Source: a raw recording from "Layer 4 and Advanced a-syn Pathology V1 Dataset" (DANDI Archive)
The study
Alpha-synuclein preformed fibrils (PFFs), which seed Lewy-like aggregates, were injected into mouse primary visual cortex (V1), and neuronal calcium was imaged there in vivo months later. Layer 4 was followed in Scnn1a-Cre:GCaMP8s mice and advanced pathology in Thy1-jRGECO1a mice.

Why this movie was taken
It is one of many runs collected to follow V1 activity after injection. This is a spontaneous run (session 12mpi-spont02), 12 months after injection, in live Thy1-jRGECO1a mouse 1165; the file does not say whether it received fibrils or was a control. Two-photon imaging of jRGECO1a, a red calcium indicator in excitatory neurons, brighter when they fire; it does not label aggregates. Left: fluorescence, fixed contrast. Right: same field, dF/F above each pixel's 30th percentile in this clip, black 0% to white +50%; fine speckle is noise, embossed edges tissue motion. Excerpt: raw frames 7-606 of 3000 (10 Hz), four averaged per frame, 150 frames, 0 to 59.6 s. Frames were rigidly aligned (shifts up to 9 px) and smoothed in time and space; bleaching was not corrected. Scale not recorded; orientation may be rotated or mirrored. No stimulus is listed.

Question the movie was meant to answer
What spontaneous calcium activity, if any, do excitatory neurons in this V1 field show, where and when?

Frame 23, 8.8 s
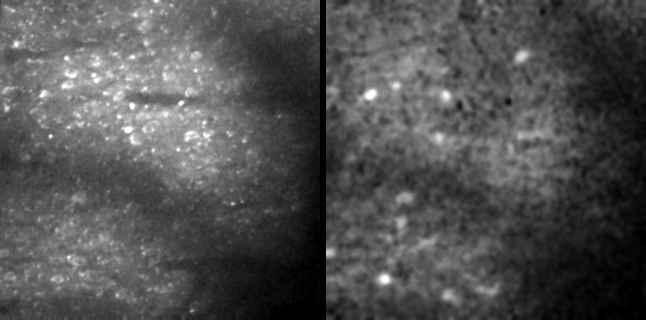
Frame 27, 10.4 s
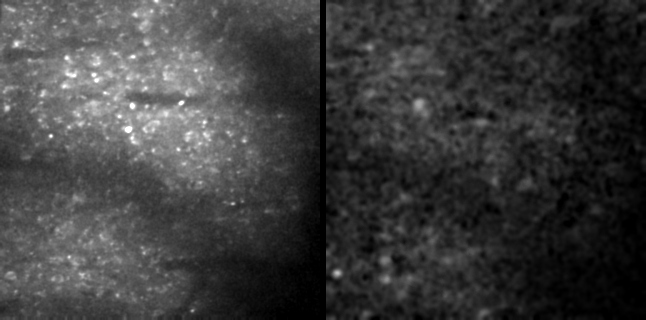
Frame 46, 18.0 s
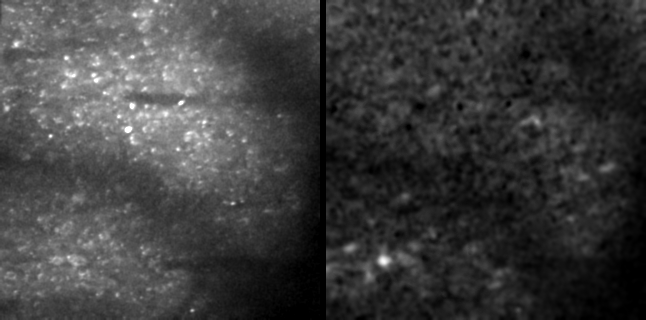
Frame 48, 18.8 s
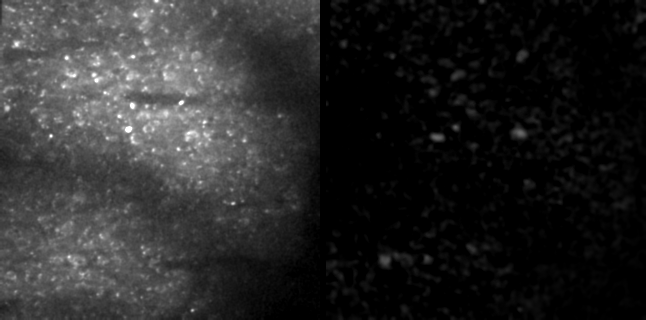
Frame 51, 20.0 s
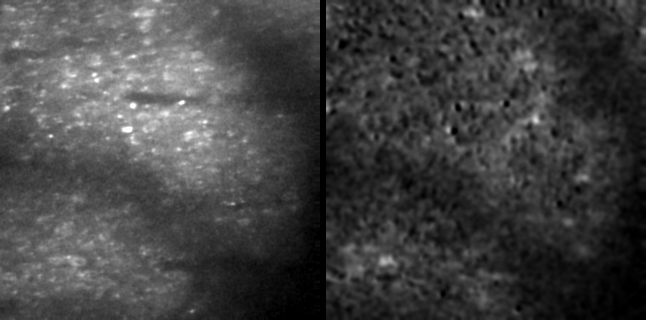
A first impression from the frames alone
Two neighbouring neurons may repeat an ordered hand-off three times. Seen: the soma nearer the slit is bright at 8.4-8.8 s, and its neighbour follows at 10.0-10.4 s. The same two positions light at 23.2-24.0 s, when the nearer soma peaks first and fades while the neighbour holds. The nearer soma is bright again near 36.4-37.2 s and the neighbour at 38.8 s. Each time the order is the same, about 14-15 s apart. The notes treat these as separate hand-offs. Inference: this could be a small repeating sequence, through a direct or shared connection, or through drive that reaches one cell earlier. Against it, the neighbour also fires without the leader at 41.6 and 44.0-45.6 s, three repeats are few, the lag varies from about 0.4 to 1.6 s, and motion accompanies parts of the second and third episodes.

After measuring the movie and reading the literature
Two neighbouring neurons: no reliable three-time hand-off
Two neighbouring nerve cells light up close together three times in a minute, but one clearly starts before the other in only two of the three, and with so few events in one hand-picked pair this cannot be told from chance and shared activity.

The test that would decide the matter, onset order in unaveraged 10 Hz data over all 3000 frames, could not be run, and the pair could not be found in either same-mouse run. What follows concerns one pair in one 60 s clip.

The two somata are real. Each lights as a compact spot at a fixed place beside the vessel slit, with neuropil-subtracted rises of about 20-30% and local residual motion under 0.6 px. The claimed order is clear in 2 of 3 episodes: B's half-rise follows A's by 0.8 s, then -0.2 s, then 1.2 s, and 12 analysis settings keep that pattern. In the second episode both cells peak in the same frame and B stays bright longer. By eye A looks slightly earlier there, but averaging four raw frames and smoothing over neighbours leaves one-frame differences unresolved, and motion is present. Processing could therefore have produced or hidden order in episode 2; it is unlikely to have produced the lags of about a second in the other two.

The full tally is mixed. Of 6 A events, B peaks 1.2-2.4 s later in 4, simultaneously in 1 and not at all in 1; one B peak is counted for two A events, and 2 of 6 B events have no A before them. The spacing is 14.8 and 13.2 s, not a rhythm.

Several results favour some relation. The forward correlation (0.52) beats all 131 circular shifts and stays in the top 0.7% of directed pairs after population regression. Exchanging events between cells, while keeping each cell's count and each frame's total, yields fewer ordered pairs than seen, 297 against 360, p 0.01, and 8.8 against 15 in the registered window, p 0.03. Shared events alone thus do not account for all ordering in the field.

They do not rescue this pair. It meets the three-fold criterion in 5.75% of those surrogates, it was picked by eye from about 12,000, and 246 directed pairs are at least as asymmetric. Masking the three listed peaks leaves no lagged correlation (0.10, p 0.50). The asymmetry test does recover planted sequences.

I infer chance selection plus shared state, with B's longer responses exaggerating peak delays. Field-wide peak counts in the episodes are high but contaminated by motion: they fall with image quality (r -0.32), and only 0-3 of 19 ROIs peak per frame in the registered window. Cause is untested. A direct synapse is improbable given lags that vary by more than a second.

The record is silent on pair timing and treatment. Ordered spontaneous activity in V1 is already reported from many cells over days (PMC8376248). Nothing here can be tied to alpha-synuclein.

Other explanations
1. Consistent early/late place of A and B in network activity: about 14%. For: A leads global brightness by about 0.8-1.2 s (r 0.26), B lags it by about 0.8-1.2 s (r 0.40-0.42); excess ordered pairs over surrogates. Against: few events, one simultaneous; global brightness contains motion; vanishes when three peaks are masked.
2. Direct link or private common drive from A to B: about 5%. For: 4 of 6 A events followed by B. Against: onset lag from about -0.2 to +1.2 s (up to 2.0 s); a direct synapse acts within milliseconds (established knowledge); 2 of 6 B events lack an A event. Cause was not tested, and observation alone cannot test it.
3. Motion, focus or processing creates the order: about 6%. For: episode 2 coincides with motion, frames are averaged and smoothed. Against: compact sources, small local residual shifts, lag signs in episodes 1 and 3 stable over 12 settings. Bleaching inflates the early right panel but the left-panel traces show the same events.

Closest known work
Nearest opened: PMC8376248, V1 layer 2/3 of awake mice, two-photon; sequences found with seqNMF in spontaneous activity within ~1 s windows persisted across days. Same: ordered activation in spontaneous V1 activity. Differs: many cells, several days, no fibrils. What would be left as new is only a two-cell order in this fibril-study mouse, which is not established here.
PMC8643497 (opened): S1, 9 months after striatal fibrils; raised spontaneous activity, higher pairwise correlation during whisking and not in stationary epochs. Correlation in smoothed traces, not order.
PMC3689151 (opened): repeating sequences in CA3 slices at 500 frames/s, tested by exchanging events between cells (the control used); cites reports doubting such sequences.
PMC6658836 (opened, only limited passages returned): title reports absence of repetitive correlation patterns between adjacent cortical pairs in vivo.
PMC6181368 (opened): Thy1-jRGECO1a half-decay 110-180 ms, so B's width is more likely prolonged firing plus averaging than sensor decay (inference).
From memory, not opened: Luczak 2007, Mokeichev 2007.

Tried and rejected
- Fixed rhythm: 14.8 and 13.2 s, with other A events between.
- Fixed 2 s lag: correlation peak there, but nothing with the three peaks masked. An earlier, wider mask (r 0.09) also hid the 21.6 and 39.2 s A events, so it was replaced. Masking removes the very evidence, so it tests only generalisation, and few events remain.
- Leaving out episodes: without 1, asymmetry p 0.09; without 2, p <0.01; without 3, p 0.04; without 1 and 3, p 0.19; the correlation peak stays at p <=0.05 in all four.
- 'Shared events explain everything': rejected, since event-exchange surrogates give fewer ordered pairs than seen.
- Power check: planted three-event 1.2 s sequences found in 100% of 200, zero lag in 2.5%; plants were cleaner than the real events.
- Two ROIs peaked at all three B times and three at all three A times, against 0.25 for random offsets, so others share the timing.
- Pair counts depend on threshold: 360 against 265 circular, 1500 against 1146.
- First registration attempt failed on a library argument, redone in a check.

